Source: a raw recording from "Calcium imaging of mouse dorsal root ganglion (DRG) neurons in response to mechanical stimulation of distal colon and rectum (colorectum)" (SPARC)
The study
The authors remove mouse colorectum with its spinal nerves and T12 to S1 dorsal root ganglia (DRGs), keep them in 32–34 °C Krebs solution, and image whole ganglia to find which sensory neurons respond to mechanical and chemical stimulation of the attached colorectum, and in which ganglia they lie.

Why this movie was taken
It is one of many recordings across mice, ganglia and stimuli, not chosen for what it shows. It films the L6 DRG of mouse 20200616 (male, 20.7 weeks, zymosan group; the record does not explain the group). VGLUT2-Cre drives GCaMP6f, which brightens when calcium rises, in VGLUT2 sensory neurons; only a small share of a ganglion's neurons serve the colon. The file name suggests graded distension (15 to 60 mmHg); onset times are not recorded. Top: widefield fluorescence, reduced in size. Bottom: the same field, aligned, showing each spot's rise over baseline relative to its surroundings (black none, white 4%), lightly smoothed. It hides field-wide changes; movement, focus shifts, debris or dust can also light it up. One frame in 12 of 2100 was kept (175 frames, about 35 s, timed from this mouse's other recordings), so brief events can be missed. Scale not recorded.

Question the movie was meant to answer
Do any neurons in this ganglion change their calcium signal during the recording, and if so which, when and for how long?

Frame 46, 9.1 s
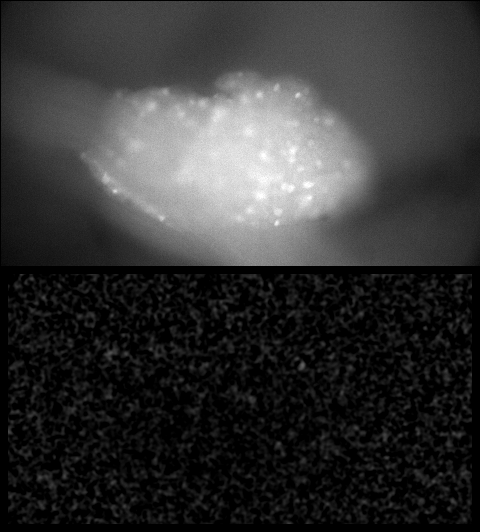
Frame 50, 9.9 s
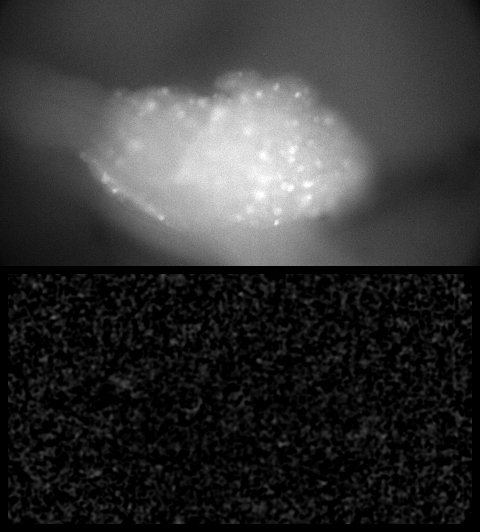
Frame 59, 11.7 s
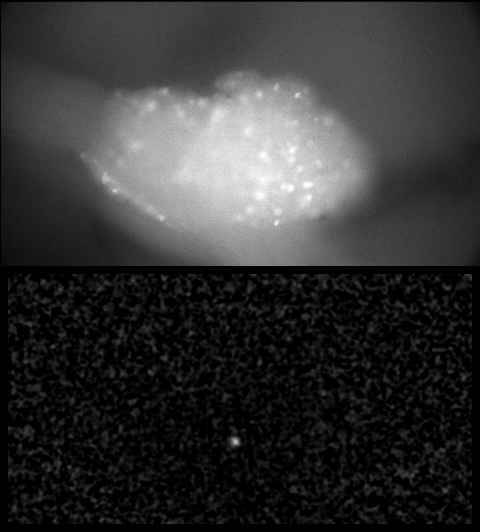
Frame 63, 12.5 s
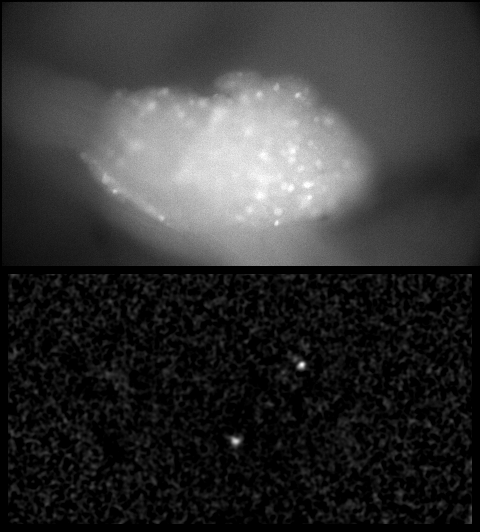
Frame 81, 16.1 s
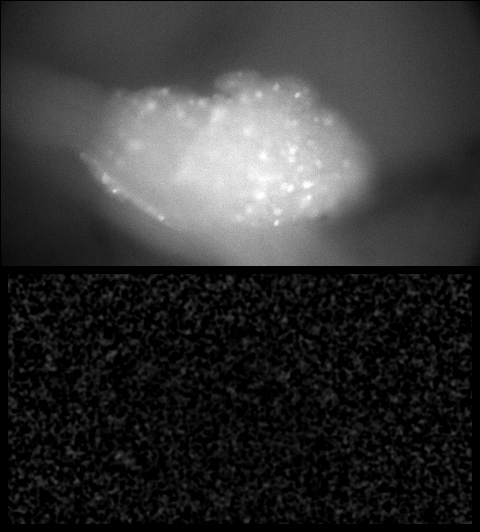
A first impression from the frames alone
Calcium waves about every 1-1.6 s during a held displacement. Seen (notes): the first bout has three peaks, at about 6.0, 7.6 and 9.1 s, nearly vanishing between. The third dips at 20.3 and 21.3 s and recovers at 20.9 and from 21.7 s. The waves do not follow small frame shifts. Established: GCaMP6f falls within about a second, so separate troughs imply that spiking slowed or paused. Inference: the ending may follow rhythmic wall contraction or pressure ripple superimposed on stretch, or the neuron may burst intrinsically. The modulation is deepest in the weakest bout, as expected if a small oscillation crosses threshold only near the lowest stretch. Only a few cycles are seen, so the rhythm is tentative.

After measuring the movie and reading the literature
Gut-stretch neuron flickers irregularly during each step
No rhythm could be shown: one sensory neuron, lighting up in four episodes that are probably bowel-stretch steps, flickers modestly within them, most simply because its firing is uneven or low-rate.

The test the claim most needs came out against it: no rhythm was found in 4 of 4 bouts. The strongest periods were 1.66, 0.4, 1.07 and 0.72 s, none above noise. Power at 0.9-2 s was no greater than irregular firing gives (p 0.26-1.0), although a steady 1% rhythm would have been detected in 61-97% of simulations. Pressure, colon movement and spikes were not recorded, so the cause is untested.

What is seen is one neuron on the upper right margin, brightening four times about 6.2 s apart. This matches four 5 s pressure steps, probably 15-60 mmHg. The same cell responds to mucosal shear for over 20 s, with irregular dips.

The reader's peaks and dips are at the stated times, but smaller than they looked. The fast signal in bout 1 correlated 0.66 with local jitter; local registration removed this and shrank the waves. The deposited excerpt has one frame in 12, and the panel is smoothed and clipped at zero, which exaggerates rounded waves and deep troughs.

Something remains. At measured noise, 4 of 4 bouts are more than one hump in two extractions. At 1.25 times noise it is 4 of 4 with weighted pixels and 1 of 4 with a plain disc; at 1.5 times, 1 of 4. Single humps injected at 16 static spots gave 0 of 64 false positives. Of four neurons tested in this movie, only this one shows it. In the second focal plane, 2 of 4 bouts passed at measured noise and none at 1.25 times. Another mouse gave 0 of 28 steps, a weak negative because its noise estimate was high. The claim is therefore about one cell in this recording.

The nearest paper opened, PMC6513768, has already described the likely cause in this preparation: colorectal afferents fire a few spikes at threshold, each giving over 3% and fading in 1-2 s. Faster firing under distension fuses (PMC7991386). Separate humps in the first bout and small later dips follow. Absolute modulation is not greatest in the weak bout, so a threshold-crossing oscillation is not needed. Contraction stays possible, since the 2021 solution lists no nifedipine and colon muscle has 1.2-2 Hz rhythms (PMC8355373). But stretch-evoked discharge survives muscle paralysis (PMC3791392).

Irregular firing about 75%, noise and jitter 17%, contraction 6%, intrinsic rhythm 2%. What is new is only one cell's uneven response.

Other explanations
1. Noise plus residual jitter makes most of the waves: about 17%. For: jitter correlation 0.66 before local registration; waves shrank afterwards; 1 of 4 bouts at 1.25 times noise with a plain disc; a bright static cell abuts A. Against: 0 of 64 false positives with injected humps in static spots; B and D show none.
2. Rhythmic wall contraction or pressure ripple: about 6%. For: the 2021 Krebs recipe lists no nifedipine; mouse colon muscle shows 1.2-1.9 Hz and about 2 Hz rhythms (PMC8355373). Against: no rhythm in 4 of 4 bouts; no consistent match with B, C, F (bout 3: -0.51, -0.23, 0.08; bout 4: 0.06, 0.23, 0.47), although A and F share 0.47 in bout 4. Untested: contraction local to one ending, and irregular contraction.
3. Intrinsic rhythmic bursting: about 2%. For: a 0.85 s peak in shear exceeds a white null (8.9 against 7.2), which did not model calcium smoothing. Against: intervals there of 9.3, 3.4, 1.8 and 2.0 s, and no matching period in distension.

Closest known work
Nearest: PMC6513768 (opened): same laboratory, preparation and stimuli; spike-resolved GCaMP6f transients, few spikes at threshold, fusion at higher rates. Left as new: only a description of uneven signal within steps in one cell; no new mechanism. Differs: nifedipine in its dissection solution.
PMC7991386 (opened): likely method paper; same stimulus, resolution limits stated; no within-step rhythm found.
PMC3791392 (opened by keyword): stretch-activated calcium transients in mouse colonic afferent endings with nifedipine and hexamethonium, so discharge does not need contraction. Endings, not somata.
PMC8355373 (opened by keyword): 1.2-1.9 Hz and about 2 Hz colon muscle rhythm; no DRG recordings found.
PMC5298880 (opened by keyword): human rectal afferents; no contraction-linked burst passage found.
PMC6288476, PMC12401814, PMC4226564: search results only, not opened.

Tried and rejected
Phase-correlation registration left jitter that correlated with bout 1; replaced by local least squares. With motion regressed out instead, only bouts 1 and 3 were significant at noise 0.6 and none of four at 0.75, against the finding; those noise levels exceeded the corrected quiet noise of 0.41.
An earlier shear single-hump test gave p 0.27; local registration gave RSS 117.6 against 27.7, but one hump is a weak null over 24 s.
Lyr2_2d as a simultaneous second plane: rejected as an assumption, since cells at shared positions have different event times.
Coherence across cells in 20200910 (0.58-0.80 among six of seven cells) was not used; shared step edges and motion contaminate it.
Excerpting: one frame in 12 (5 Hz) could alias changes faster than 2.5 Hz, though calcium decay damps these; panel smoothing and zero clipping exaggerate rounded waves and deep troughs. Raw-panel extraction shows the excess is not made by the panel alone. Size reduction and video compression cannot be undone.
Cannot be run here: full-rate spectrum, pressure or colon video, nifedipine. No near-identical frame pairs. Two scripts stopped on coding errors; the unfinished parts were rerun.

